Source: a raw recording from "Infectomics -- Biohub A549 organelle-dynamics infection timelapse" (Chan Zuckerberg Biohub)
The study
Live A549 human lung adenocarcinoma cells carrying fluorescent reporters were imaged in 3D over time on Mantis, a label-free and light-sheet microscope, to collect organelle dynamics with and without virus. With this marker the archive lists 6 uninfected fields (well C2) and 30 dengue fields (MOI 5; five wells).

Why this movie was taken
It is one of the fields labelled dengue virus, MOI 5, not chosen for what it shows. Left: fluorescence, green = SEC61B (endoplasmic reticulum), magenta = pAL40 (viral infection reporter). From general knowledge, not the record, flavivirus sensors of this kind are anchored in the endoplasmic reticulum and move into the nucleus once cut by the viral protease. Right: label-free phase of the same field, one plane. 67 frames, 30 min apart, 3 to 36 h after infection (taking the archive's time as the first frame); 0.227 µm per pixel. Fluorescence is a projection that may not span the cells' whole depth, at fixed contrast with gamma 0.7; the brightest parts can saturate. Bleaching, drift and focus are uncorrected. Row C wells look unlike row D whatever their label, so an unrecorded treatment is possible. Fields of one well can overlap.

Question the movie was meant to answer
Do the endoplasmic reticulum marker, the infection reporter and the cells' shape and number change over these hours, and if so when and in which cells?

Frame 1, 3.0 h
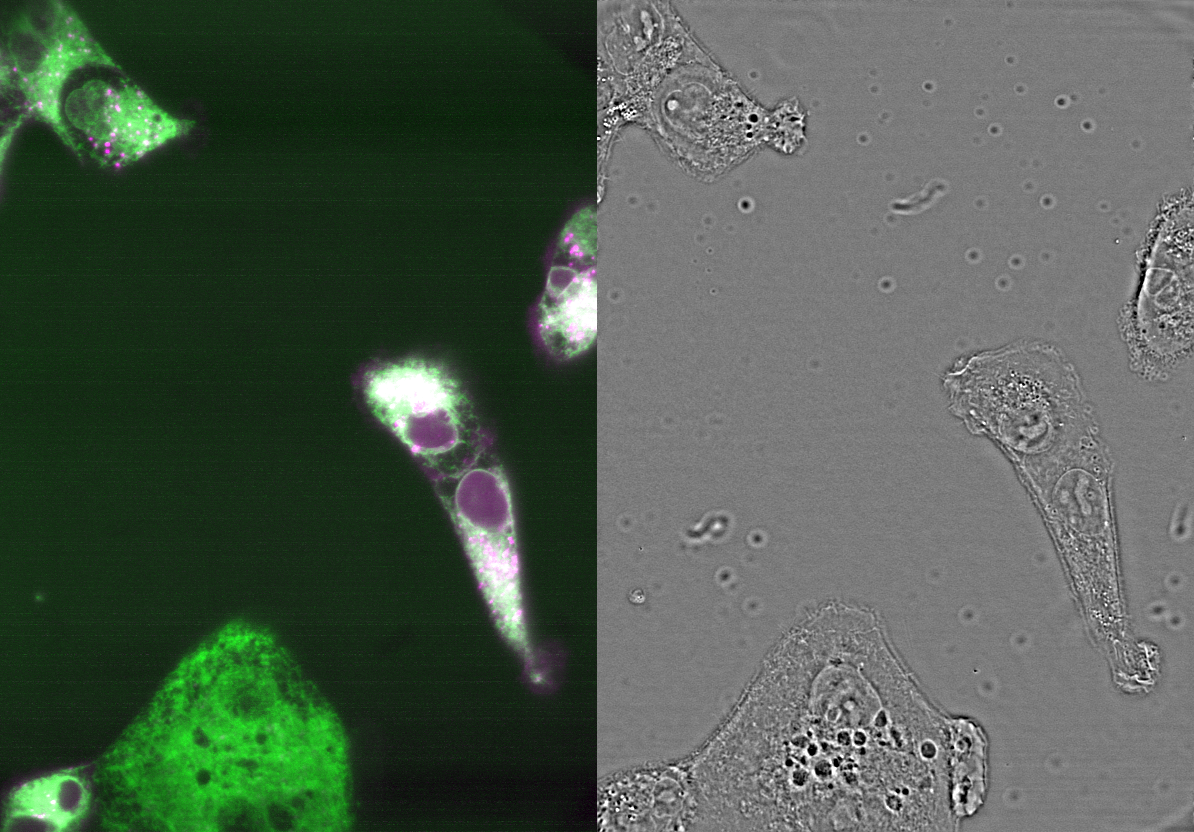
These A549 lung epithelial cells carry SEC61B, a subunit of the translocon through which new proteins enter the endoplasmic reticulum (ER), so it outlines the nuclear envelope, perinuclear sheets and peripheral tubules. Dengue virus depends on this organelle: in other work its polyprotein is made and cut at the ER, whose membranes are then remodelled into replication compartments. The pAL40 sensor should report that viral protease by moving from ER to nucleus, so the experiment asks whether sensor, ER and cell survival change together.

At 3 h the cells are sparse, attached and spread, with intact nuclei and nucleoli in phase. In the elongated pair, which could be two cells or one binucleate cell, SEC61B rims both nuclei and grades from dense perinuclear ER into fine tubules. Both nuclei already hold diffuse sensor, while much of it overlaps the ER and some sits in puncta, perhaps lysosomes or aggregates. Much viral protease is unlikely this early, so this nuclear signal is probably a baseline from strong expression or leak, and only a rise above it would suggest infection. The broad, vacuole-bearing cell below has ample SEC61B but almost no detectable sensor, so its infection could pass unreported.

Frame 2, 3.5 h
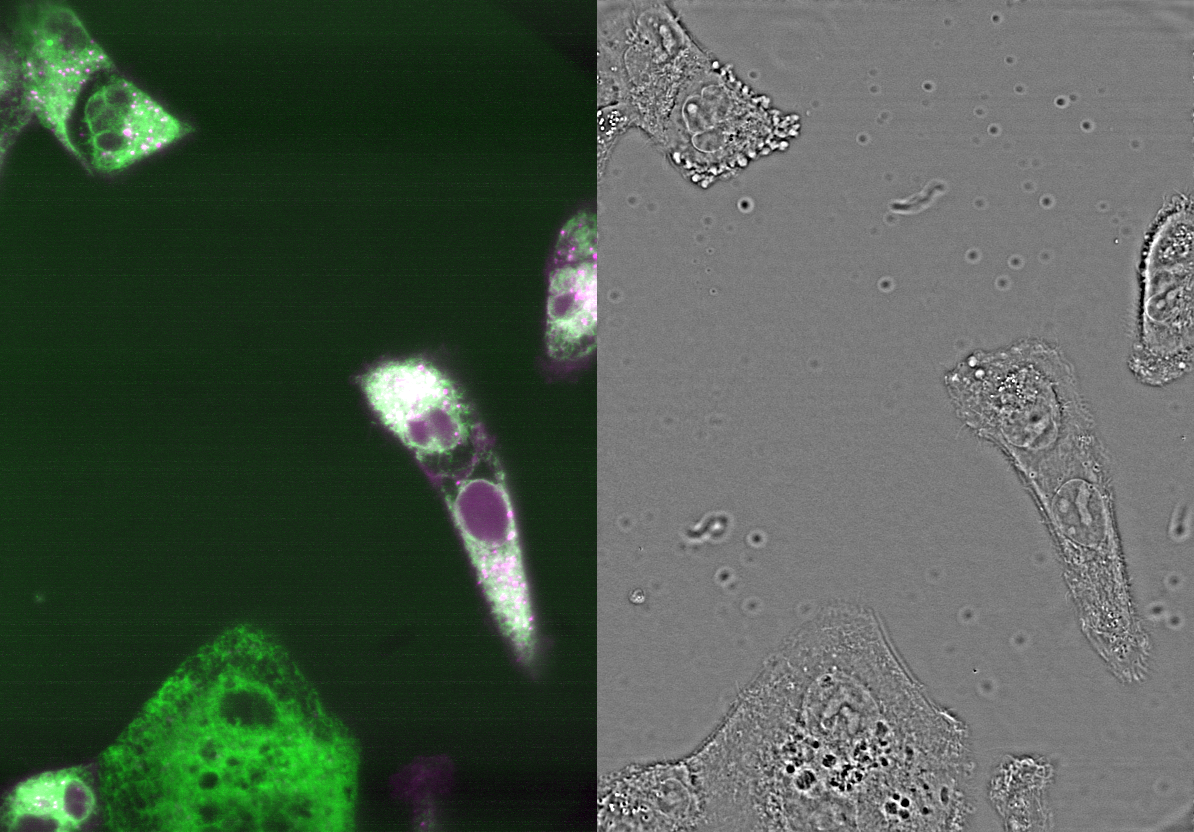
The cells are remodelling their edges, with no sign yet of a viral response: nuclear sensor in the elongated pair stays close to its 3 h level. Actin and adhesion turnover probably drives the edge changes. The pair's narrow tip has lost its ruffle, and the upper-left cell has replaced the ruffle on its pointed end with a fringe of small blebs along its free edge. Blebs form where contracting cortex lets membrane bulge; with the nucleus still visible, this could be retraction or transient stress, and does not by itself mean death.

The folded ruffle the broad cell carried on its flank at 3 h has collapsed, and a separate thin flap now stands beyond it, perhaps a neighbour's leading edge, containing faint sensor but little SEC61B. Such ER-poor regions suggest that some sensor is soluble or on other membranes, which fits a baseline leak.

SEC61B now crosses the pair's upper nucleus, suggesting an envelope fold or overlying ER. The broad cell's nucleus also stands out more clearly, so a changed imaging depth may explain both.

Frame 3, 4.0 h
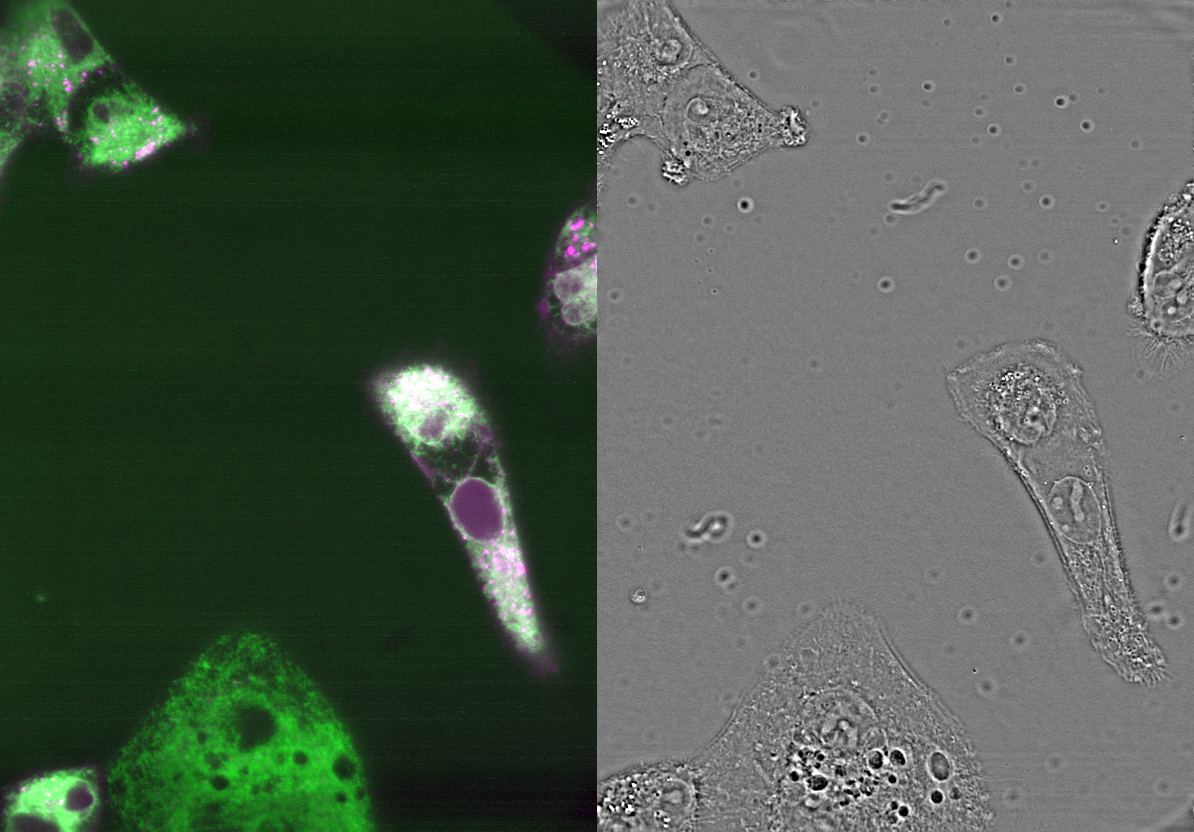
The upper-left cell has recovered from its blebbing: most of its free edge is smooth again and two corners carry folded ruffles instead, as its tip did at 3 h, while its nucleus persists. The cortex has probably re-formed under the bulges and actin protrusion has resumed, which supports the transient reading over death.

Adhesion turnover continues elsewhere. At the right edge two cells lie together: a SEC61B-rich cell with at least two nuclear outlines, now drawing in its lower end and leaving hair-like retraction fibres, and above it a SEC61B-poor cell filled with coarse sensor puncta. The thin flap beside the broad cell has gone. The broad cell has spread that way, and large new vacuoles lie close to the margin where its ruffle folded at 3 h. They exclude SEC61B, so they are not swollen ER carrying this marker; macropinosomes fit best, though no uptake is seen.

The pair's lower nucleus gains no sensor, so there is still no evidence of viral cleavage. SEC61B now covers more of the upper nucleus in a changed pattern, so either a shifting envelope fold or overlying ER could produce it.

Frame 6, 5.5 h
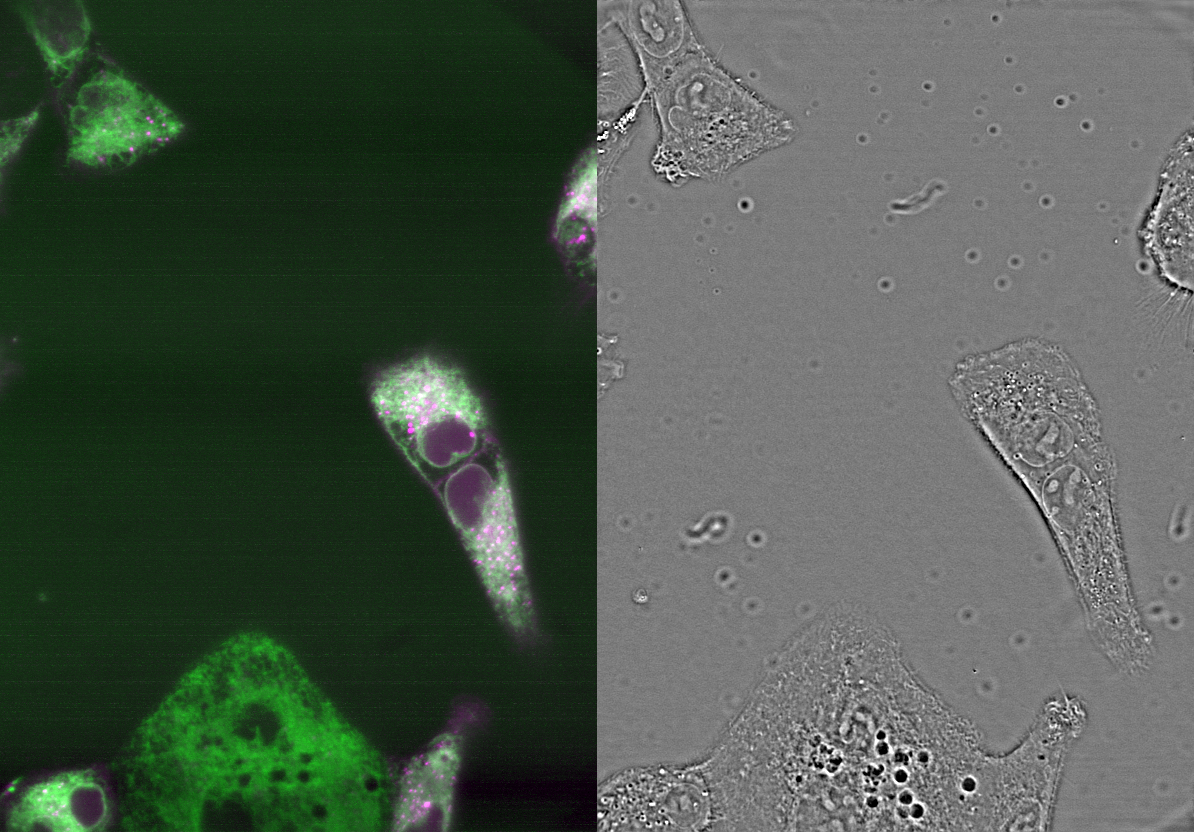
The elongated pair is repositioning its nuclei: the upper one has moved 4 to 5 µm down until the two almost touch, while the lower has moved slightly up to meet it. Microtubule motors pulling on the nuclear envelope could do this. No boundary is visible between them in phase, which favours one binucleate cell without proving it. As the upper nucleus moved, SEC61B traced a sharp curved groove inside it, now reduced to a notch, so part of the earlier signal there was a real envelope fold, which the nucleus has largely smoothed out. Both nuclei hold similar sensor, already dimmer than at 3 h, so there is still no sign of viral cleavage.

The flap beside the broad cell was probably a neighbour's leading edge. That neighbour has crawled in, with sensor-rich cytoplasm, its own SEC61B and a ruffling tip poor in ER.

The upper-left cells have pulled apart. The triangular cell blebbed again along its edge at 4.5 h, then returned to ruffles at its corners. At the right edge the SEC61B-rich cell has moved up out of the lower position, leaving the SEC61B-poor, sensor-punctate cell at the end anchored by long retraction fibres.

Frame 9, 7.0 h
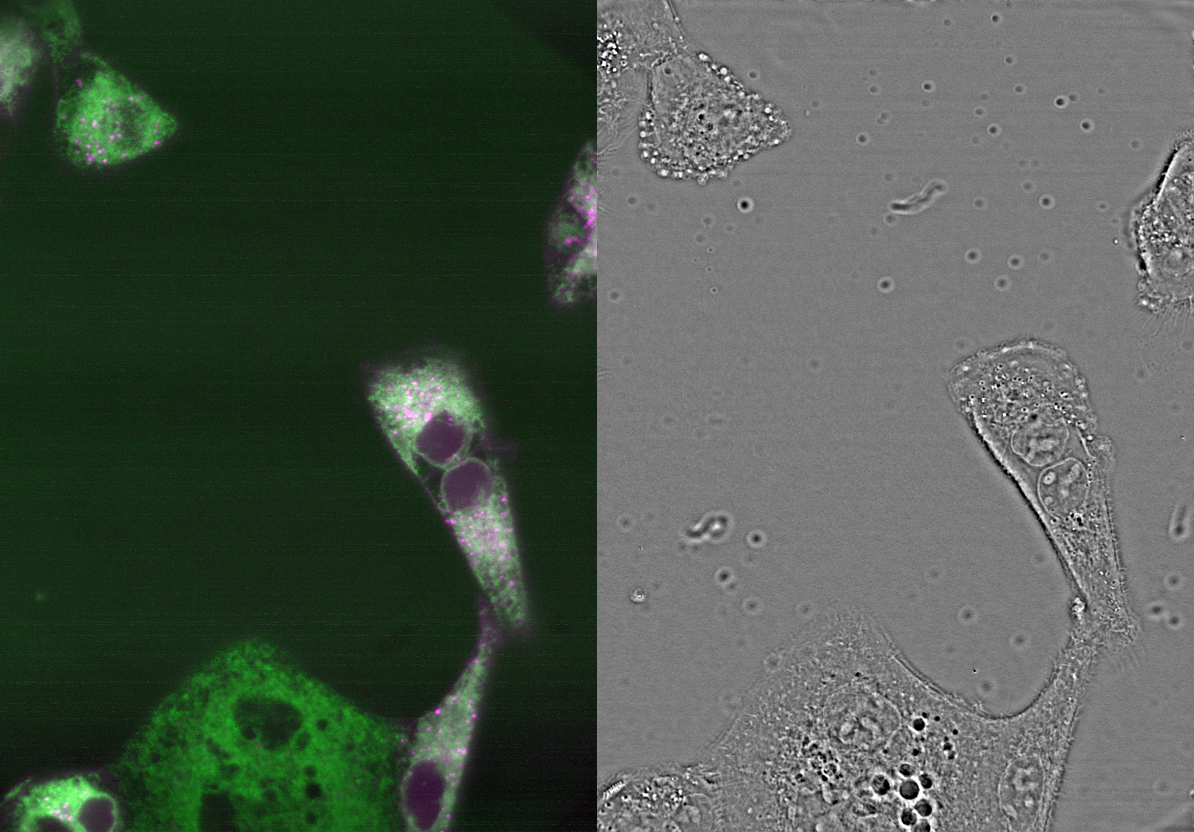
The sensor-rich neighbour beside the broad cell is migrating toward the elongated pair, and by 7 h its tip reaches the pair's tail. It advances steadily, with an ER-poor ruffle in front and SEC61B filling the stalk behind. This fits actin-driven protrusion, with ER drawn in later, probably along microtubules. Its nucleus, now in view, holds diffuse sensor much like the pair's, which supports a shared baseline over viral cleavage; the pair's lower nucleus has lost about half its 3 h sensor signal, the opposite of a cleavage response. The broad cell's nucleus still shows none.

The pair's nuclei now touch. Notches came and went in each, so their envelopes are being deformed repeatedly, probably by cytoskeletal forces. A sensor-containing, ER-poor ruffle arose at the flank beside them and left a step in the outline. That could mark a boundary between two cells, so my leaning toward one binucleate cell is weaker.

The triangular cell's recovery did not last: blebs spread from its corners around most of its free edge. It remains attached with ER throughout, so sustained cortical stress is plausible, but death is not shown. At the right edge SEC61B-rich cytoplasm reappears below the SEC61B-poor cell, so the two neighbours are probably sliding past each other.

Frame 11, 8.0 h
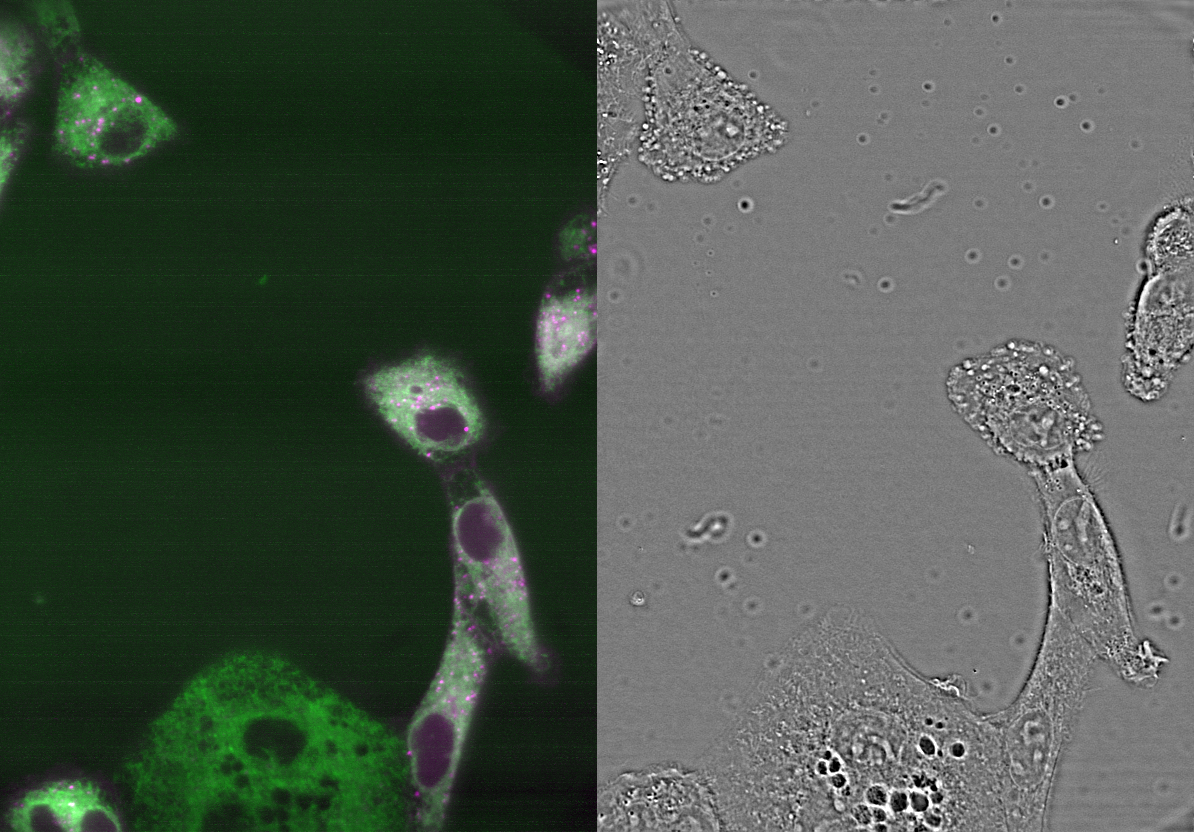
The elongated pair is pulling apart, and this settles my earlier doubt in favour of two cells: each half keeps its own nucleus and dense SEC61B-marked ER, and between them is a narrow neck with faint sensor and only a few ER tubules. A binucleate cell tearing in two could look similar, but the step seen at 7 h fits an existing boundary better.

As they separated, the upper cell shortened and lost its smooth edge, and by 7.5 h blebs covered much of its margin. Its nucleus and ER remain intact, so contraction with weakened cortical attachment is likelier than death. The lower cell stays smooth and now ruffles at its far tip, probably crawling away and stretching the neck. The sensor-rich neighbour has advanced along its flank.

Nuclear sensor does not rise in any of the three cells, and in the lower cell it is under half its 3 h level, so this separation comes without evidence of viral cleavage. The triangular cell still blebs around an intact nucleus. At the right edge the SEC61B-rich cell, with its nuclei, has crawled down past the SEC61B-poor cell, which now sits above it as a small rounded body still holding sensor puncta.

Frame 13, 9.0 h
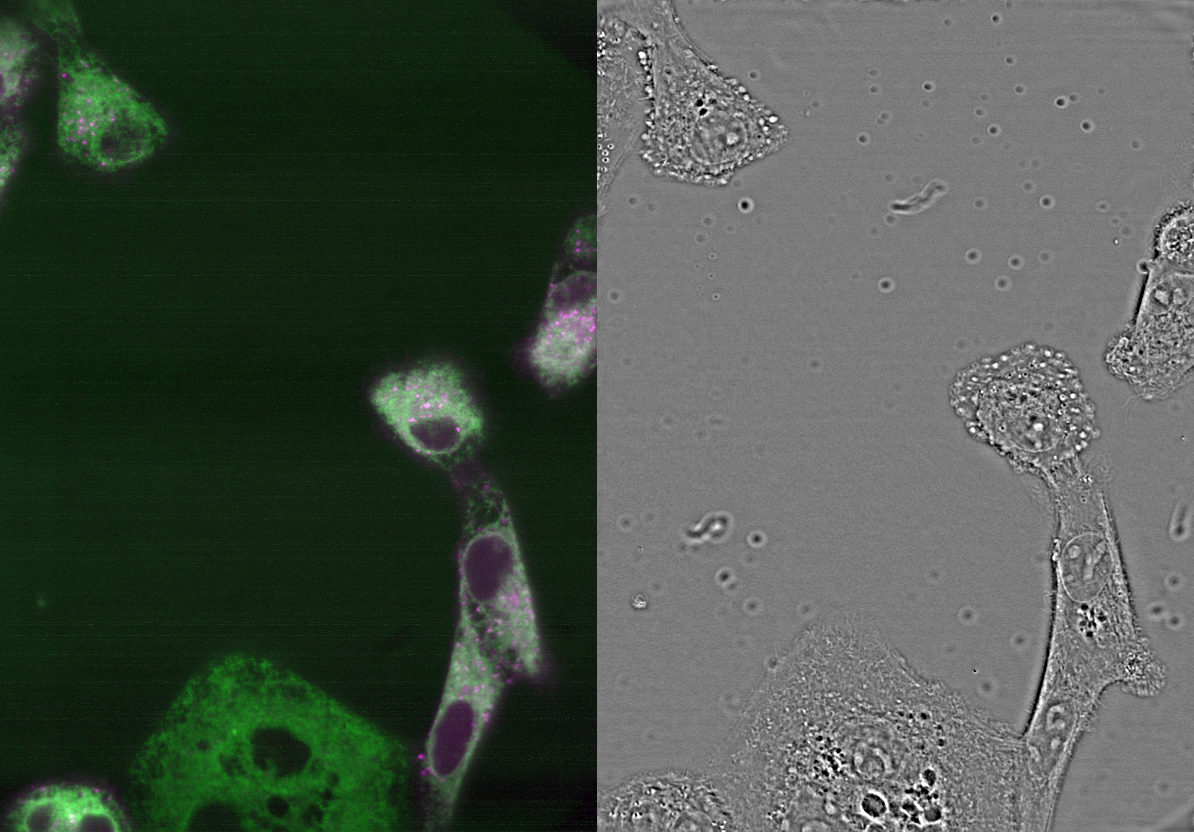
The separation has stalled: the two cells still share a short, ER-poor neck. What moves is the lower cell's interior, as its nucleus shifts away from the upper cell while its far tip hardly advances. The cytoplasm left behind the nucleus widens and contains an open network of SEC61B tubules, probably drawn out along microtubules. This weakens my 8 h idea that the lower cell was crawling away and stretching the neck; nuclear repositioning and spreading toward the upper cell fit better.

The upper cell stays contracted and blebbing around an intact nucleus. The triangular cell's blebs largely subsided by 8.5 h, then partly returned, so its cortex is repeatedly failing and recovering rather than heading steadily to death. The broad cell raised a ruffle beside the neighbour, then resorbed it as its concave margin straightened. The right-edge cell ruffles and turns its lower end outward.

Nuclear sensor does not rise clearly in any cell, so viral cleavage remains undetected.

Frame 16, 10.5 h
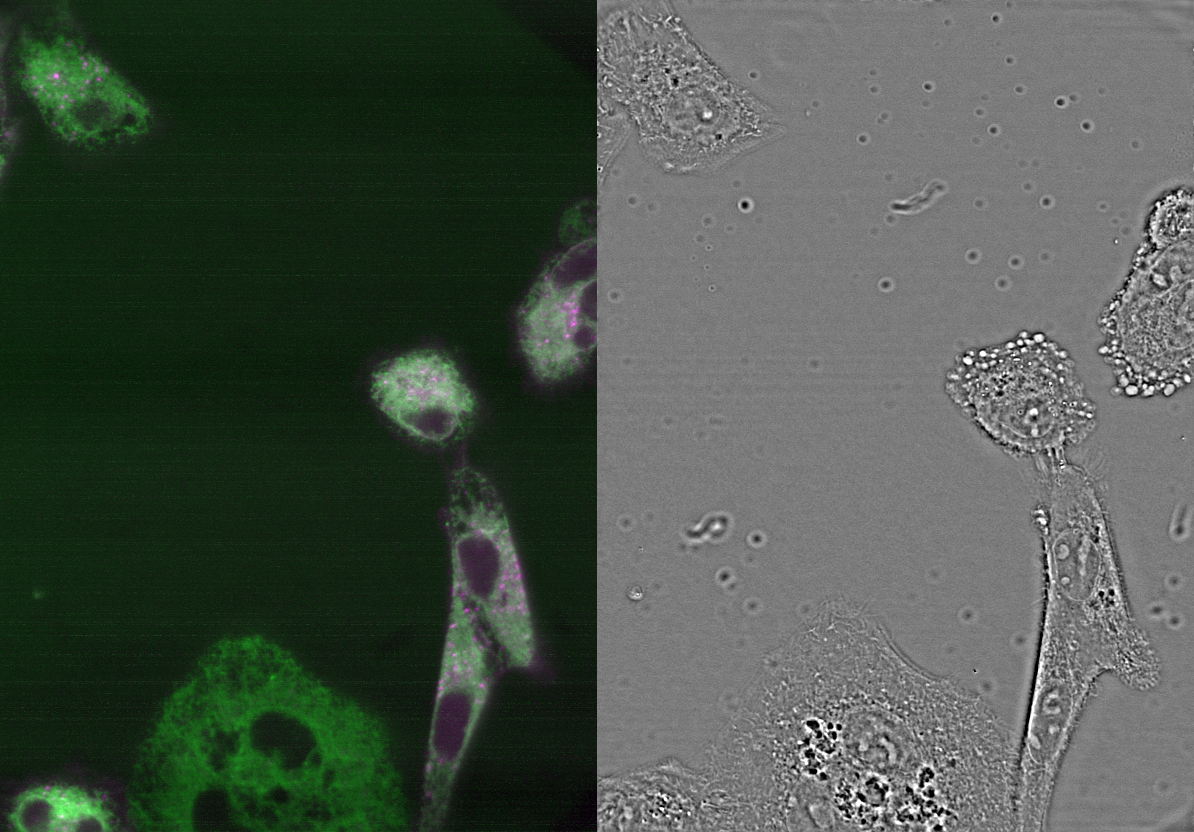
Edge blebbing is switching between cells rather than marking one cell for death. The triangular cell loses nearly all its blebs by 10 h and then has a thin, spread margin with fine fibres, so its cortex and adhesions have probably recovered. The right-edge cell does the reverse: smooth at 9.5 h, ruffling at 10 h, ringed with blebs at 10.5 h around visible nuclei. Local contractility could explain this, though virus or imaging stress remains possible.

Separation of the two cells has resumed after its stall: their sensor-bearing neck thins to fine strands with little detectable SEC61B, as the upper cell contracts slightly and still blebs. The lower cell's nucleus has stopped moving away.

The broad cell raises a brief folded ruffle at 9.5 h, and its vacuoles later become more clustered and prominent. Macropinocytosis could link these, but focus may add contrast and no uptake is seen.

Nuclear sensor shows no clear rise, leaving viral cleavage undetected.

